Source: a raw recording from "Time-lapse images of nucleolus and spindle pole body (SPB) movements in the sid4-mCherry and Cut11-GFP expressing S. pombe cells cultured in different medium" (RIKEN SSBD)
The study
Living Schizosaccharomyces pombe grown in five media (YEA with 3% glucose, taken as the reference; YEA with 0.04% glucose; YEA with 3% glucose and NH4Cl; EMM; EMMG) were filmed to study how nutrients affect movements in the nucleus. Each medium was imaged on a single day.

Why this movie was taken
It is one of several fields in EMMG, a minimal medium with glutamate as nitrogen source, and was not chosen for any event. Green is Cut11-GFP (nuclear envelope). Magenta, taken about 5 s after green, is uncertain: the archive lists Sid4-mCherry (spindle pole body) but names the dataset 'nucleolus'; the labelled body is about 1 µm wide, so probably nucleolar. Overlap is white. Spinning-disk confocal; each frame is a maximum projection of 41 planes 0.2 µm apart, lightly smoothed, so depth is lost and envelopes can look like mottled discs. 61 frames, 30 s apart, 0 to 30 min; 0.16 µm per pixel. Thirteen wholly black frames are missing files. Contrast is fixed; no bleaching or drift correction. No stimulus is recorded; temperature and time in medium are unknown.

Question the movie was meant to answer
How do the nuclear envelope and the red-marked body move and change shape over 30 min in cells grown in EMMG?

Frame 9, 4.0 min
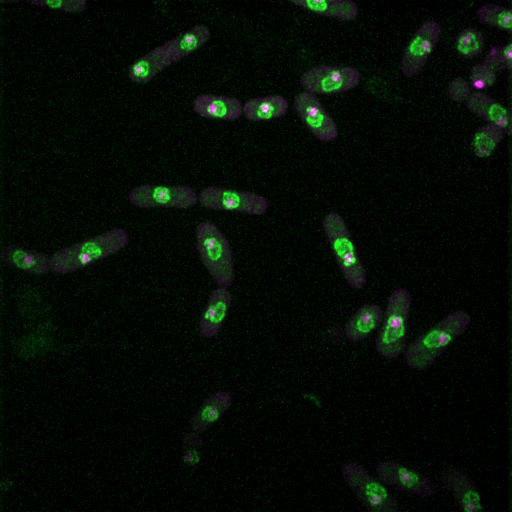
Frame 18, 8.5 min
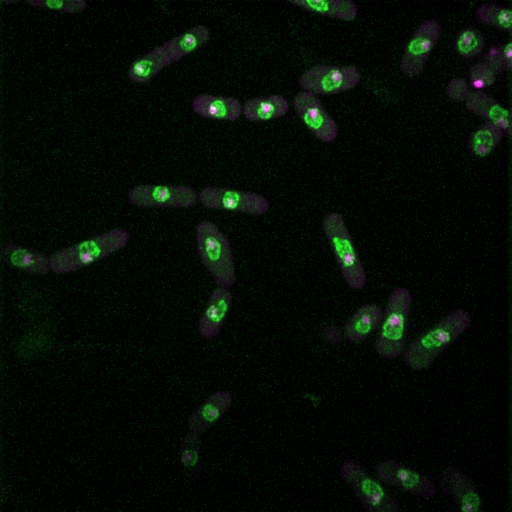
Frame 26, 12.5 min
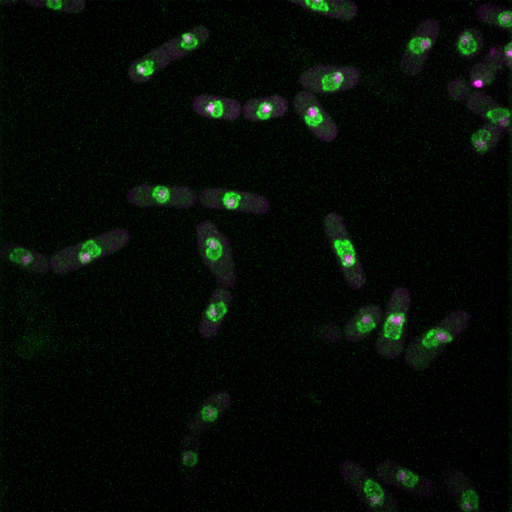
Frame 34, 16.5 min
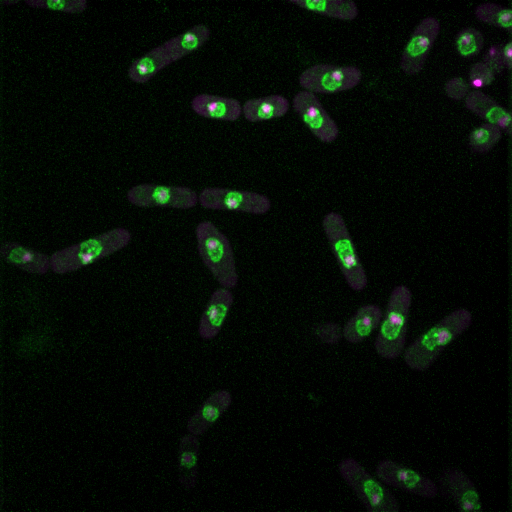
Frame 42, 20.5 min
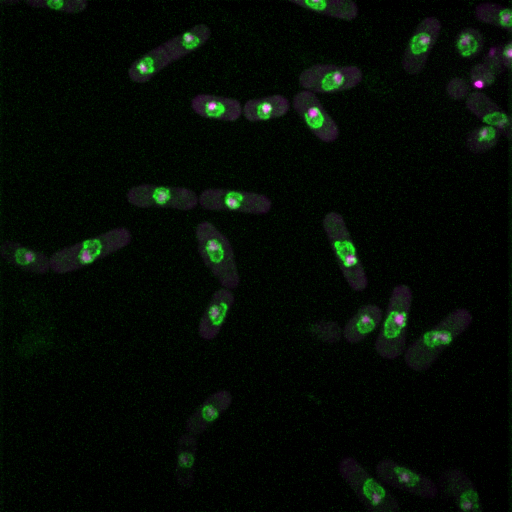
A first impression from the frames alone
Envelope folds return at the same place, the border between the marked body and the rest of the nucleus. Seen: the long central nucleus is pinched behind the body at 4 min, notched at 13 min, smooth at 14.5 min and notched again at 30 min. The small cell is cleft beside its body at 6.5 to 8.5, 18 to 19 and about 28 min, filling out between. Inference: a mechanical step between nucleolus and chromatin, or a lasting envelope tether there, may set where the envelope buckles under load. A fold returning to one site is not expected of random loading on a uniform shell.

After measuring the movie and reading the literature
Nuclear notches lean toward the nucleolus-like body
In flattened movies of living fission yeast, dents in the outline of the nucleus fall mostly on the half holding a red-marked, probably nucleolar body in 69 of 90 nuclei with enough dents, but the bias is modest, partly explained by a dimmer envelope there, and its cause is untested.

The tests that the mechanical claim needs (3D curvature, microtubule removal, a stiffness or tether readout, a confirmed nucleolar label) cannot be run on these projections. The one that could, whether notches follow the body, did not favour it. What follows is about place and recurrence only.

The nucleus of a growing fission yeast changes shape all the time. Here two nuclei were said to fold repeatedly where a red-marked, probably nucleolar body meets the rest of the nucleus. I traced outlines three ways (green threshold, green plus red, and a rim normalised to local brightness) and measured each indentation against the body.

The claim about place holds for one of the two. In the long nucleus a waist lies 0.36-0.52 um from the body edge, against 1.4-1.6 um for a mirrored body; it is present in 54-67% of 48 frames, against 6-8% elsewhere. It weakens, returns and deepens after 25 min, with bright envelope beyond it. The small cell also dents repeatedly on one side, but mid-nucleus, as far from the body edge as from that of a mirrored body, and stays mostly notched from 18 to 30 min.

Across six movies in three media, most notches fall on the body's half in 69 of 90 nuclei (green plus red), 72 of 102 (rim) and 62 of 90 (green). The five other movies lean this way with the combined outline, but EMMG1 is only 8/14 with green, and deep notches in EMMG1 and EMMG2 show no clear lean.

Two facts limit its meaning. First, the Cut11 rim is 8-18% dimmer beside the body, as expected from low pore density over the nucleolus (PMC8967992). Simulated random grooves with 20% Cut11 loss already score 0.59-0.62. The observed mean is 0.66-0.71; against 0.60 and without the discovery movie, only the combined outline remains significant (p=0.0025; 0.27 and 0.077 for the others). Second, the body hardly turns, so body-fixed and cell-fixed sites cannot be separated. In seven nuclei whose body moved, notches did not follow it better than chance; 14 of 71 overall seemed to, which rotation of the whole nucleus would also give. Maximum projection can also turn lobes at different depths into a notch.

The nearest work opened shows microtubule-driven envelope fluctuations in this organism with this label (PMC4490570), reportedly strongest near the spindle pole body (PMC6829894); nucleolus-associated envelope deformation is known in budding yeast (PMC12090705). Left as new is a weak lean toward the body's half. A stiffness step or tether is possible and untested.

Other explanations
(a) Cut11 depletion pulls the outline in, or leaves a gap. For: dim rim beside the body in 6/6 movies; a neighbouring nucleus looks like an open cup with the body in its mouth. Against: bright envelope lies beyond the long nucleus's neck; the normalised rim outline keeps the bias, though it is itself vulnerable to strong depletion (0.77 at 50% loss). Explains all of the population bias 35%, some of it 85%.
(b) Cell-fixed load or geometry with a body that hardly moves. For: body direction nearly fixed (mean resultant 0.94); over 71 nuclei the notch is no tighter in the body frame (0.60) than in the lab frame (0.62) or shuffled (0.59); in 7 nuclei whose body moves, body frame 0.37, lab 0.52, shuffled 0.37, none at p<0.05. Against: 14/71 follow the body at p<0.05 (about 3.6 expected), but rigid rotation would also give this. As cause of recurrence at one site: 55%.
(c) Stiffness step or tether at the body border: compatible with the lean, untested, and not supported by the small cell's notch position: 20%.
(d) Projection: a maximum projection can show two lobes at different depths as a notch, and hides dents facing the lens (shallow simulated dents vanished). Cannot be excluded for either named nucleus: 20%.
(e) Early mitosis in the long nucleus: undivided at 30 min: 5%.

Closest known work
Nearest: PMC4490570 (passages opened): fission yeast Cut11-GFP, 3D contours; microtubules drive transient envelope fluctuations, and loss of chromatin tethers makes defects longer-lived. Same: organism, label, recurring deformations. Differs: 2.5 s sampling for 5 min; no mapping to the nucleolar edge in the passages read. What is left as new: only the weak lean of notches toward the body half over 30 min, in three media.
PMC6829894 (passages opened): review; fluctuations most prominent near the SPB, nucleolus distant from it, so a different preferred site if the body is nucleolar.
PMC8967992 (passages opened): lower pore density over the fission yeast nucleolus; supplies rival (a), not folds.
PMC12090705 (passages opened): budding yeast envelope evaginations that carry rDNA/nucleolus after Nem1 loss; cites Witkin 2012 (PMC3381997, not opened; its title calls the envelope adjacent to the nucleolus a membrane sink during mitotic delay). Same: nucleolar envelope as a special domain. Differs: species, mutant or arrest, outward flares.
PMC1993828 (abstract only): vesicle-like mechanics of mitotic fission yeast nuclei.

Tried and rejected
Drift, saturation and repeated frames as the cause: rejected. A first all-movie run gave no output and was redone in parts. Shallow 3D dents in simulation were invisible in projection, so that run is not a positive control; through-depth grooves are: border grooves score 0.95-1.00 on the body half, random ones without depletion 0.51-0.60. Pooled by notch rather than nucleus, EMMG1 (green, 0.49) and EMMG2 (0.51-0.58) show little or no nearness to the body over a mirrored one. Deeper notches weaken the bias. Body-following inconclusive. One track around a bright non-nuclear blob (78,483) is removed in a check but included in the counts of checks. The 1.2 px threshold and 30-90 deg flank were not pre-registered.

